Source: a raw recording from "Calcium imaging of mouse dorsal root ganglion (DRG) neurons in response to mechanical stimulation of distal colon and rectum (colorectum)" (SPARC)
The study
The authors keep dorsal root ganglia (DRGs, T12 to S1) connected to the colorectum ex vivo in 32–34°C Krebs solution, stimulate the colorectum mechanically and then chemically, and map which neurons respond and where.

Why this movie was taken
It is one of many recordings made to survey DRG responses; it was not chosen for what it shows and may be uneventful. It films an L6 DRG of mouse 20200917 (saline group) in widefield; "Lyr2" probably means a second focal layer. VGLUT2-Cre x Ai95D neurons express GCaMP6f, brighter when calcium rises. Stimulus, from the file name: graded colorectal distension, steps from 15 to 60 mmHg; onset times not recorded. Only a small share of the neurons serve the colon. Left: fluorescence, reduced in size. Right: same field, aligned, each spot's rise over its baseline relative to its surroundings (black none, white 7%), lightly smoothed; it hides field-wide changes, and movement, focus shifts or debris can light it up; rings or crescents when tissue shifts are probably dust. 175 frames, one in 7 of 1225, so brief events can be missed. No time stamps (complete recordings last about 30–35 s); scale not recorded.

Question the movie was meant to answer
Do any neurons in this ganglion change their calcium signal during colorectal distension, and if so which, where and when?

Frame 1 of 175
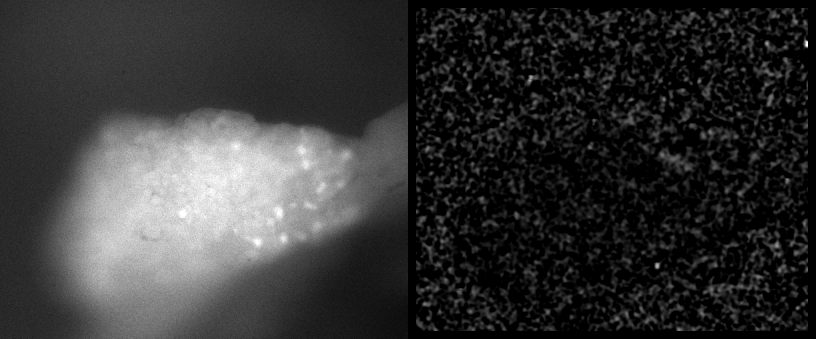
The L6 ganglion holds the cell bodies of sensory neurons, each with one axon that splits, one branch running to peripheral tissue and the other toward the spinal cord. A few supply the colorectum, mainly through the pelvic nerve as known from other work; most serve other targets and should ignore the gut. When distension stretches the gut wall, mechanically gated channels depolarise the endings and spikes travel to the ganglion. Spikes that invade the soma open voltage-gated calcium channels, so GCaMP6f brightens within a fraction of a second and fades more slowly as calcium is cleared. Steps from 15 to 60 mmHg should recruit low-threshold afferents first and high-threshold, probably nociceptive ones later.

For now the ganglion looks quiet. Discrete bright somata cluster toward the narrow end, where the ganglion tapers into a nerve or root, with a few more in the middle; the rest glows diffusely, as expected from VGLUT2-lineage neurons lying out of focus. Steady brightness could reflect more sensor, higher resting calcium, injury or sharper focus, so it does not mark colonic neurons. The relative-rise map shows scattered noise, a faint diffuse patch over the ganglion and isolated specks, none convincingly a responding soma.

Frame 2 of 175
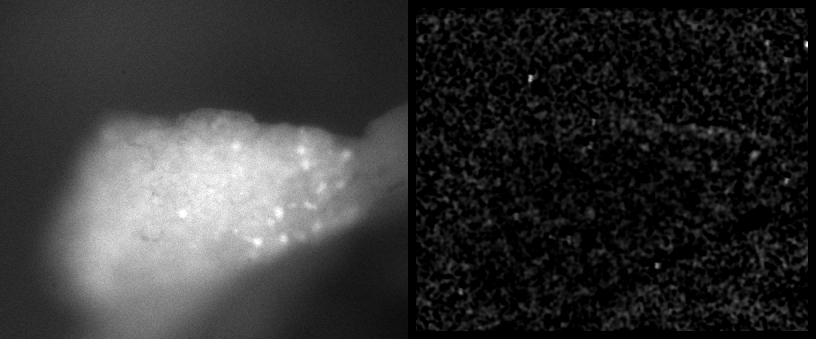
The ganglion is still at rest here, and no neuron has clearly fired. A faint line of apparent rise traces its upper margin near the narrow end, but the tissue has not moved since the first frame, whose stronger noise probably hid the line. An outline like this shows that the resting position or focus differs slightly from the baseline used for comparison. Calcium entry should instead brighten individual, roughly round cell bodies.

One spot deserves watching: a soma-sized rise, only a few percent, over the already bright cell body at the upper edge of the taper. A weakly activated afferent could look like this, but so could a bright cell lying slightly differently from its baseline position, and its coincidence with the edge signal favours the latter. A real spike-driven transient should rise and decay while the ganglion stays in place. The other bright somata show no comparable rise.

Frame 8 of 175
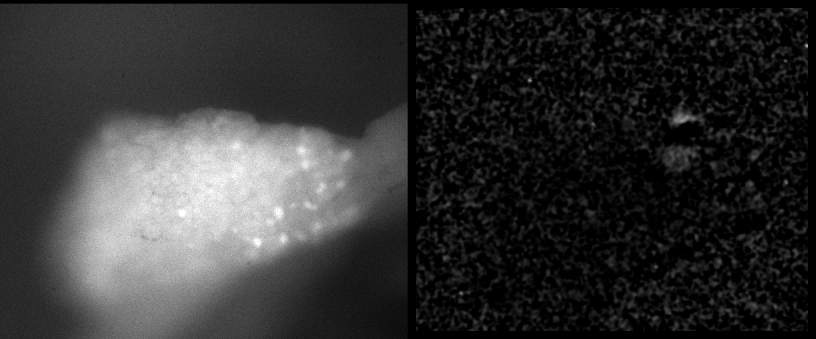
The ganglion is pulled abruptly out of its resting position by the current frame, moving about half a soma width, and no neuron gives a convincing calcium response. The colon swelling at a first pressure step and tugging the pelvic nerve is the likeliest cause: two other recordings of this ganglion, at other depths, jump at the same frame, which drift or random flow would not do.

The patch inside the upper margin has a different origin. It fades by frame 3 and returns by frame 5, before the ganglion moves at all, so displacement did not make it. It is several somata wide, has no bright cell body beneath it, and now lies across a dark gap from a crescent at the margin. That fits something soft and out of focus swaying at this spot better than neurons firing together.

The candidate soma at the upper edge of the taper held its weak rise while the ganglion was at rest and dims as it is displaced. It never rose and decayed independently, which favours position or focus over spikes.

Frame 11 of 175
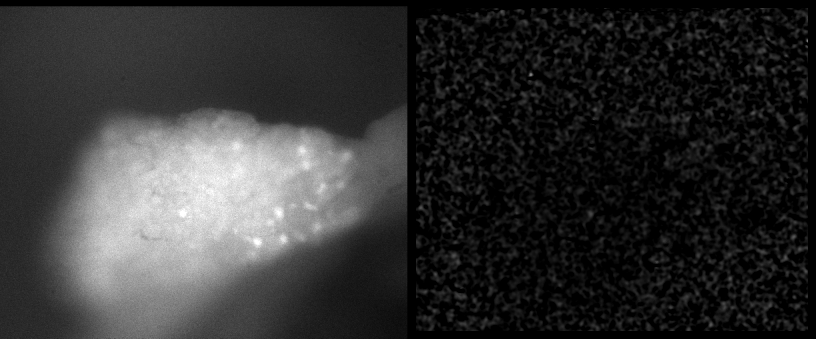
The ganglion completes its shift, reaching nearly one soma width from rest, and holds there instead of slipping back; no neuron shows a calcium response. A sustained offset is what a held distension would produce by keeping the nerve under tension.

The inner patch and the marginal crescent, with the dark gap between them, persist to frame 10 and have almost gone by the current frame although the ganglion has stayed put. Their loss takes about 0.2 s if this is a complete recording. Calcium clearance from a group of active somata would usually leave a tail fading at different rates from cell to cell, so a joint disappearance with no change in the cell bodies again argues for something moving locally over the tissue.

The candidate soma at the upper edge of the taper also sinks into the noise, leaving no decaying transient of its own, so it should not be counted as a colonic afferent on this evidence. The other bright somata stay steady. Any low-threshold afferents here are silent, out of focus or absent from this layer.

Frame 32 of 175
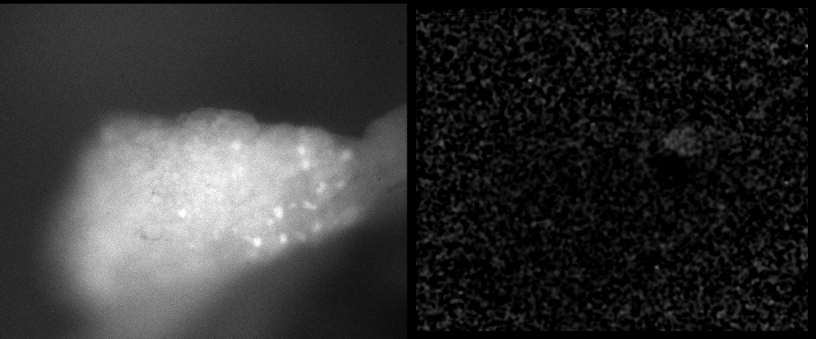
The first pressure step probably ends here: the ganglion stays displaced by nearly one soma width until frame 31, then relaxes to about half that by the current frame, and no neuron gives a convincing calcium response. The hold lasts 24 frames, close to 5 s if the recording lasts 35 s. The same type of preparation was distended elsewhere in computer-controlled 5 s steps [PMC6513768], so the movement can serve as a rough stimulus clock. Incomplete return suggests the gut or nerve keeps some slack or residual stretch.

The patch inside the upper margin waxes and wanes about every four frames throughout the steady hold, each time paired with a dark area that swaps sides with it. It is strong now, with the dark area on its inner side. Such repeated reversal while the ganglion is still rules out whole-tissue rocking, and no cell body brightens beneath it.

The bright somata toward the taper stay steady. A low-threshold muscular afferent should have fired across this step, so any that lie in this layer were missed or too weak to resolve.

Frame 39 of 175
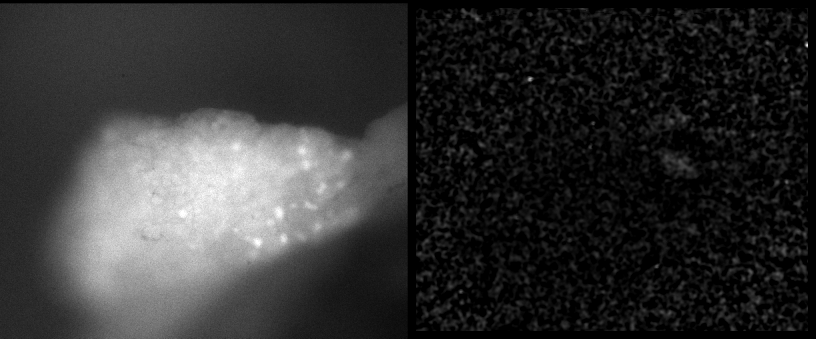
The ganglion rests between steps, and no neuron shows a convincing calcium response. It does not rock: its position stays constant, about half a soma width from where it began. Over the same frames the patch inside the upper margin fades into noise, a weak band runs along the margin toward the taper, and then the pattern flips, with the strongest rise now where the dark area was and a fainter patch across a dark gap nearer the margin.

Neurons that had just fired would brighten and fade in place. An exchange of gain and loss between adjoining areas, with no cell body changing in the fluorescence and the tissue stationary, points to a soft structure swaying over this part of the ganglion, such as loose connective tissue or a trapped droplet stirred by the bath.

The bright somata near the taper hold steady. No neuron resolved here fires as the pressure comes off or in the pause that follows.

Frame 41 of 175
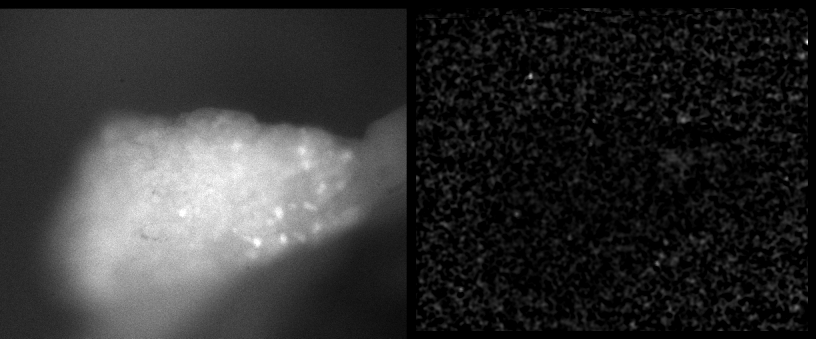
A second distension step probably begins here: at frame 40 the ganglion is pulled from about half to about one and a third soma widths from its starting place within a single sampled step, and it stays there. The jump comes 32 frames after the first, and farther out, as expected from a programmed series of increasing pressures, although displacement need not scale with pressure. No neuron shows a convincing calcium response in these two frames.

A compact rise at the upper margin appears with the jump, across the dark gap from the inner patch, and then both weaken. The marginal spot is about soma-sized, but it lies on the tissue edge where no distinct cell body brightens, so the moving edge explains it better than spikes. Faint specks beside the bright somata on the lower edge of the taper are close to the noise and do not amount to recruitment. The bright cell bodies otherwise hold steady.

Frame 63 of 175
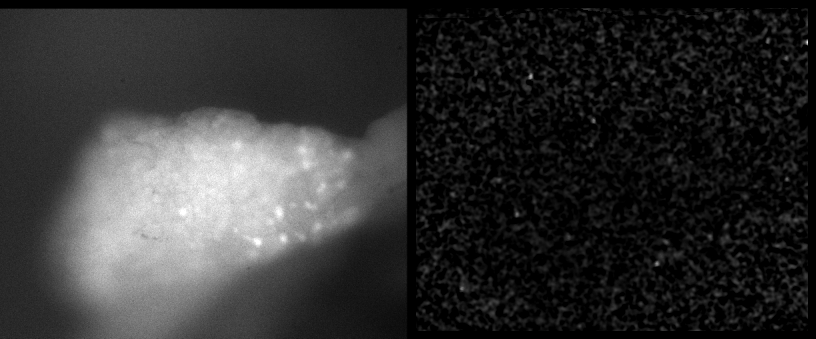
The gut is probably held at the second pressure throughout this interval, because the ganglion stays pulled about one and a third soma widths from its starting place; no neuron shows a convincing calcium response. A faint rise of about 1% over a soma-sized spot mid-ganglion, between the isolated bright cell and the taper group, is present around frames 42–44. On its own it barely exceeds noise, although a weakly driven afferent would begin this way.

The diffuse patch inside the upper margin keeps alternating with its dark partner while the ganglion is still. Slow calcium build-up in a blurred neuron would not swap sides like this, and no cell body brightens there, so a locally swaying structure remains likelier.

The specks near the lower edge of the taper persist almost unchanged, as do others lying off the tissue, which fits fixed camera or dust spots rather than firing neurons. The bright somata also hold steady. Most colonic afferents here, if any, are not firing enough to raise somatic calcium detectably.

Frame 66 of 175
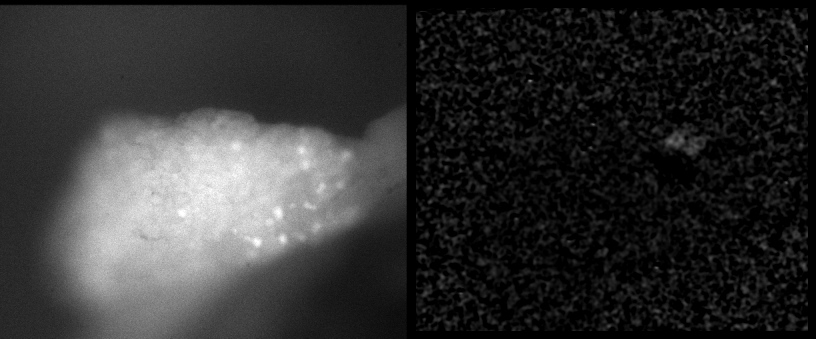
The second step probably ends here, and no neuron shows a convincing calcium response. The ganglion drops back at frame 65, from about one and a third to less than one soma width from its starting place. The hold lasted 25 frames, about 5 s if the recording lasts 35 s, matching the first, so a timed distension explains these shifts better than bath flow or drift.

The patch inside the upper margin returns and strengthens over about two frames, with a dark area on its inner side. That onset is fast enough for spike-driven calcium entry. However, the pairing repeats the arrangement seen when the first step ended, spans several cell widths and has no brightening soma beneath it, so a change in the swaying structure is the better explanation.

The speck near the lower edge of the taper dims and breaks up at the same step as specks lying off the tissue, strengthening the view that it is a fixed camera or dust spot. The bright somata hold steady.

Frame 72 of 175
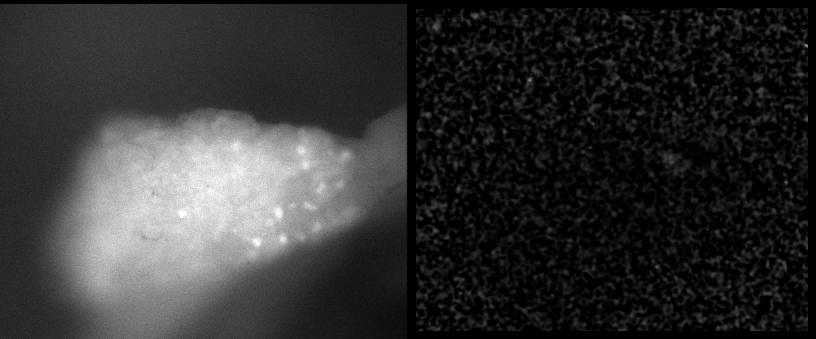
The ganglion rests between the second step and whatever follows, and no neuron shows a convincing calcium response. Its position barely changes, so it is not rocking. Only the patch inside the upper margin alternates: it fades within two frames, returns with its dark partner at frame 70, then fades again, and by the current frame a faint rise sits where the dark area was. Repeated firing could make a neuron brighten twice, but it would not move the gain onto the adjoining dark area, and no cell body changes there in the fluorescence.

The two peaks are four frames apart, about 0.8 s if the recording lasts 35 s, although sparse sampling could disguise a faster rhythm. Propulsive colonic contractions are usually much slower and would tug the whole ganglion. A pump or vibration stirring a loose structure at this spot is likelier. The bright somata stay steady through the pause.

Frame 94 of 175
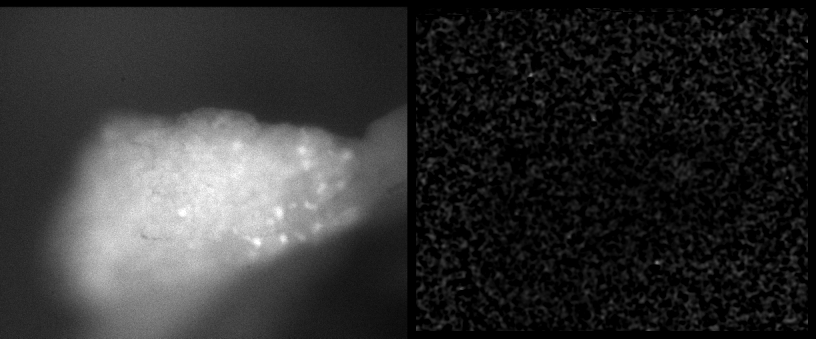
One neuron probably fires at the start of a third distension step. At frame 73 the ganglion is pulled again, to about one soma width from its starting place, and holds there. From the same frame a compact spot mid-ganglion, between the isolated bright cell body and the bright group at the start of the taper, brightens against its surroundings. It peaks near 4% at frame 77, falls to about 1% by 80, rises to about 2% at 83–86 and is back to baseline from 87. If the recording lasts 35 s, it peaks in under a second and lasts just under 3 s, plausible for a burst or two of spikes followed by calcium clearance.

The spot is a little narrower than the bright somata and has no dark partner. It fades while the ganglion stays in place, so displacement does not explain it. No distinct soma is visible there at rest, as expected for a dim or slightly out-of-focus neuron. A response at onset that dies away during the hold suggests an afferent sensitive to the change in stretch, or one that adapts.

The bright somata stay steady. The patch inside the upper margin only continues its own alternation.

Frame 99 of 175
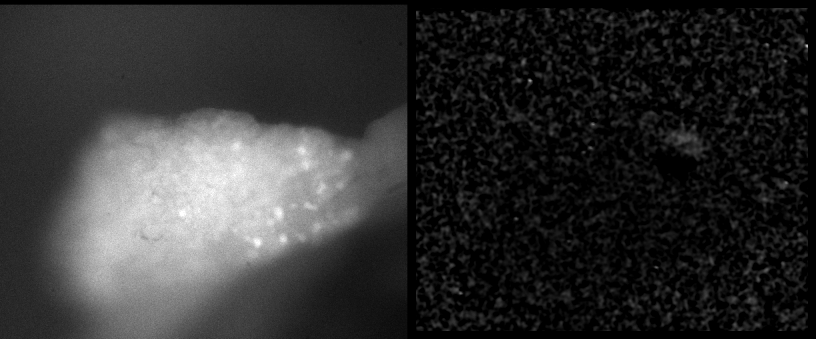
The third step probably ends at frame 98, when the ganglion relaxes from about one to about two-thirds of a soma width from its starting place; no neuron shows a convincing calcium response. This hold again lasted 25 frames, about 5 s if the recording lasts 35 s. The neuron that brightened as the step began stays at baseline through its end and its release, so it signalled the onset, or adapted, rather than reporting sustained pressure.

The patch inside the upper margin appears weakly at frame 95 with its dark partner on the inner side, fades by 97, then returns more strongly by 99. The first appearance comes while the ganglion is still, so it belongs to the same local alternation of about four frames, and the release only strengthens it.

The bright somata stay steady, and the new pinpoint specks on the taper are too small for cell bodies and appear alongside others off the tissue.

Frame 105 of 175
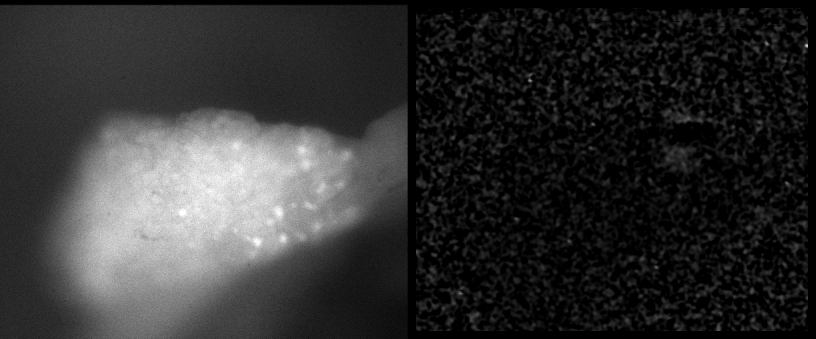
The ganglion rests between steps until the current frame, when it just begins to move outward again; no neuron shows a convincing calcium response. The patch inside the upper margin holds through frame 100, vanishes by 101, returns weakly at 103–104, then flips. By the current frame its place is dark, while a faint rise occupies the former dark area and a thin band lies along the margin. Firing neurons would brighten and decay where they sit, and the ganglion is almost stationary for most of this, so the reversal belongs to something swaying locally.

The appearances at frames 95, 99 and 103 are evenly spaced, about 0.8 s apart if the recording lasts 35 s. That regularity suits a pump or vibration better than colonic contraction, although sparse sampling could disguise the true rhythm. The mid-ganglion neuron stays silent and the bright somata hold steady, as expected while pressure is off.

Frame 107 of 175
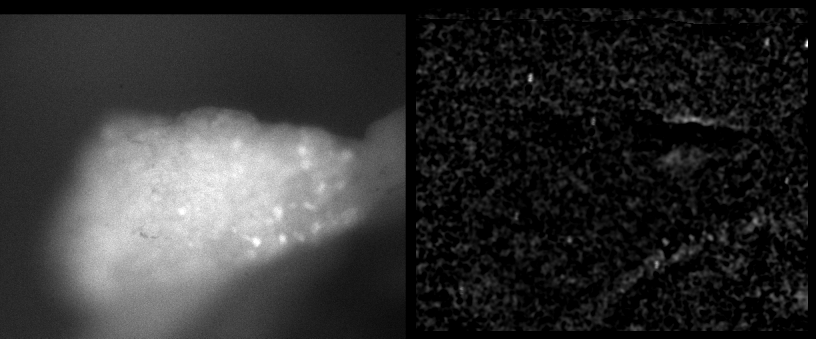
A fourth and probably strongest distension step begins here. The ganglion is pulled by about one and a half soma widths in one sampled step, to more than two from its starting place, and stays there. The jump follows the last by 33 frames, the same spacing as between the second and third, and it appears at the same frame in two other recordings of this ganglion.

The movement draws the tissue outline: the upper margin brightens, the dark strip inside it widens, and a new band of rise follows the lower edge of the taper almost end to end. Neurons recruited by distension should light up as scattered somata, not as a continuous outline, so whole-ganglion movement and some refocusing explain this. Within that lower band a few small round rises lie on or beside already bright somata. Activated afferents could hide there, but these appeared with the shift, and only a rise that outlasts it or decays on its own would support firing.

The mid-ganglion neuron that brightened at the third step shows at most a hint of a rise by the current frame.

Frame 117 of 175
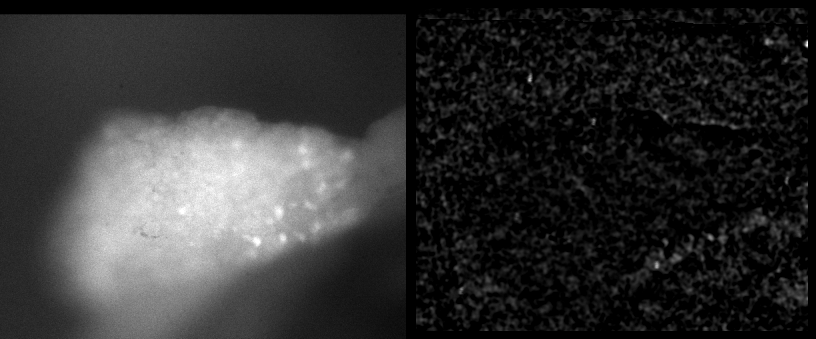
The mid-ganglion neuron probably fires again at the start of the fourth step. The spot that brightened at the third step rises to nearly 3% at frame 108, two frames after the pull began, and fades to baseline by about 115. It lies in the same place relative to the tissue although the ganglion now sits more than one soma width farther out, so it belongs to the ganglion and not to dust on the optics. It also fades while the ganglion is held still. A second brief response tied to a step onset strengthens the case for a distension-sensitive afferent, though this one is weaker than the first.

The rest of the ganglion only holds its position, as expected from sustained pressure. The thin marginal line, the dark strip beneath it and the band along the lower edge of the taper persist, while the inner patch comes and goes. The soma-sized rises in the lower band neither climb further nor decay separately, so they still read as an edge effect, although weak sustained firing there cannot be excluded while the ganglion stays displaced.

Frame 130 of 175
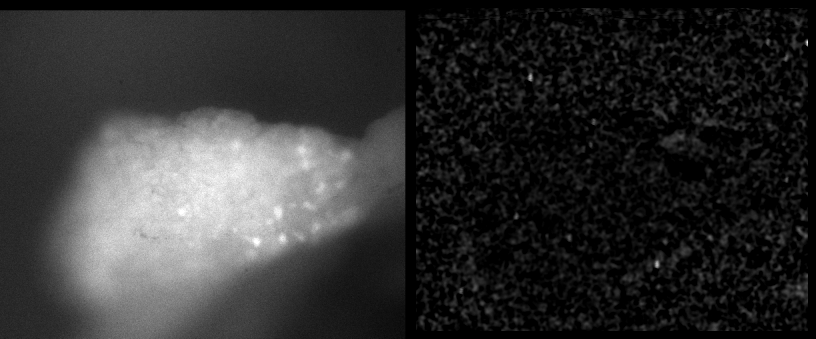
The fourth step probably ends at the current frame: the ganglion holds its displaced position until frame 129, then starts back. The hold lasted 24 frames, close to 5 s if the recording lasts 35 s, like the three before it. Four holds of equal length match the protocol used elsewhere with this type of preparation, 15, 30, 45 and 60 mmHg for 5 s each [PMC6513768], so distension is much the likeliest cause.

The small rises beside the lower-edge somata fade together with the tissue outline as the ganglion moves, leaving no separately decaying transients. Other bright somata show equally flat dips for exactly as long, so these are effects of position, not recruited afferents. One pinpoint there remains, but it resembles the persistent specks off the tissue.

The mid-ganglion neuron is quiet for most of the hold. A faint rise of about 1% at frames 126–128 could be renewed weak firing but barely exceeds noise.

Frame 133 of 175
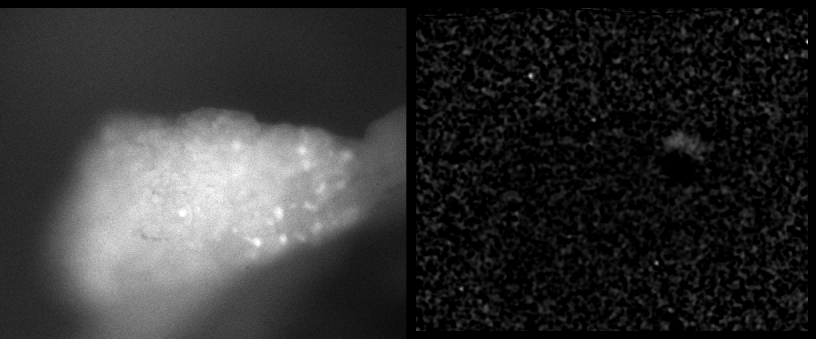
The ganglion keeps returning from its displaced position as the gut presumably unloads, while no neuron shows a convincing calcium response. It is still a little over one soma width from its starting place, so most of the pull has gone but not all. The last traces of the outline along the upper margin and lower taper disappear after frame 130.

The inner patch strengthens through the current frame, and its dark partner becomes more compact. A ramp like this could come from sustained firing, as GCaMP6f accumulates signal over successive spikes. However, the patch is several cell widths across and no soma beneath it brightens. Because the map measures rise relative to surroundings, a truly active cluster could darken its neighbours, but roughly all around it, not mainly on one side. A local swaying structure still fits better.

The lower-edge pinpoint dims without spreading into a soma-sized rise, and the bright cell bodies hold steady.

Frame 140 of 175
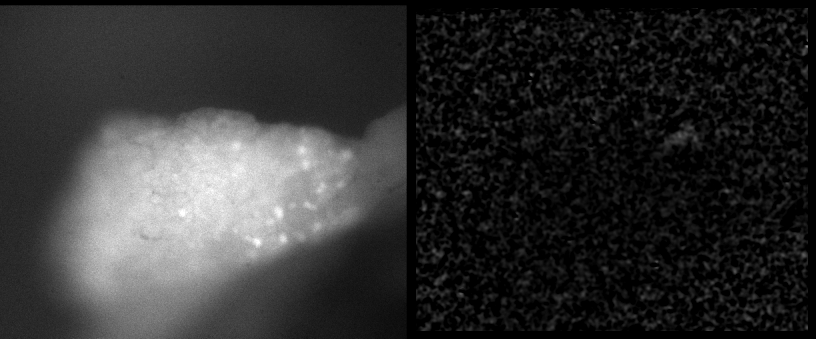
The ganglion creeps slowly back toward its rest position, and no neuron shows a convincing calcium response. After the earlier steps most of the return came within a frame or two; after this larger one it is still going on, from just over one to about 0.8 soma width from the starting place over this interval. Slow recoil of a stretched gut and nerve, or slow emptying of the colon, would both do this.

The inner patch and its dark partner fade together by frame 135, are strong again at 137–138, then weaken, leaving an oblique smear through the current frame. The peaks at 133 and 137 are again about 0.8 s apart if the recording lasts 35 s, the same spacing as before and during the steps. An external driver such as a pump or vibration, indifferent to gut stretch, is therefore likely, and the creeping ganglion does not follow this rhythm.

The pinpoint at the lower edge of the taper sinks toward noise alongside one off the tissue, and the bright somata stay steady.

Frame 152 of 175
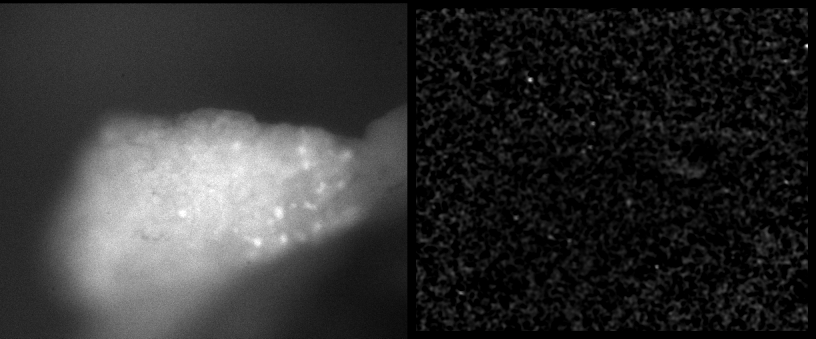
The mid-ganglion neuron probably fires again, this time after the distension has ended. The spot that brightened at the third and fourth step onsets rises from frame 143, 13 frames or about 2.6 s after the release began if the recording lasts 35 s. It reaches about 4% at 146–147, sags by 151 and is climbing again by the current frame. It lies in the same place in the tissue, and its time course differs from that of the specks off the tissue, which brighten more gradually and do not fall back with it, so a fixed spot exposed by movement is unlikely.

The ganglion meanwhile finishes its slow return, settling near the position it held between steps. A late discharge could come from the colon contracting or refilling after unloading, from after-discharge, or from spontaneous firing; nothing in the frames separates these. It does mean that the neuron's activity is not confined to step onsets.

The inner patch peaks near frames 142, 146 and 150, still about 0.8 s apart, and by the current frame its gain and loss have changed places again. The bright somata stay steady.

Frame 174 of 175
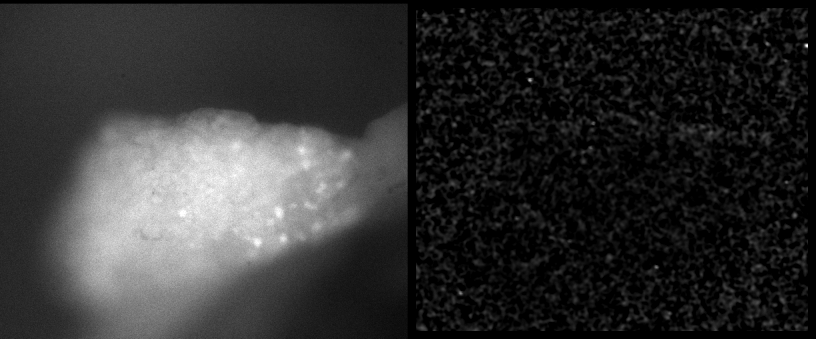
The mid-ganglion neuron probably finishes its late discharge here. The spot brightens a second time to about 3% at frames 153–156, then fades gradually through 161 and sits at baseline for the rest of the interval. The fade takes roughly 1–2 s if the recording lasts 35 s, plausible for calcium clearance. The ganglion does not move over these frames, so the fall cannot be blamed on displacement.

The tissue is now settled, about 0.6 soma width from where it began, with no further pull, so no new distension is evident. The inner crescent lasts through frame 156, and a broad, faint band inside the upper margin then waxes and wanes about every four frames, alternating with the inner area. The band spans many somata and none brightens in the fluorescence, so it continues the local swaying.

The bright somata end essentially as they began. Apart from the mid-ganglion cell, no neuron in this layer shows an independent rise; other colonic afferents may be out of focus, too weakly driven, or missed by sparse sampling.

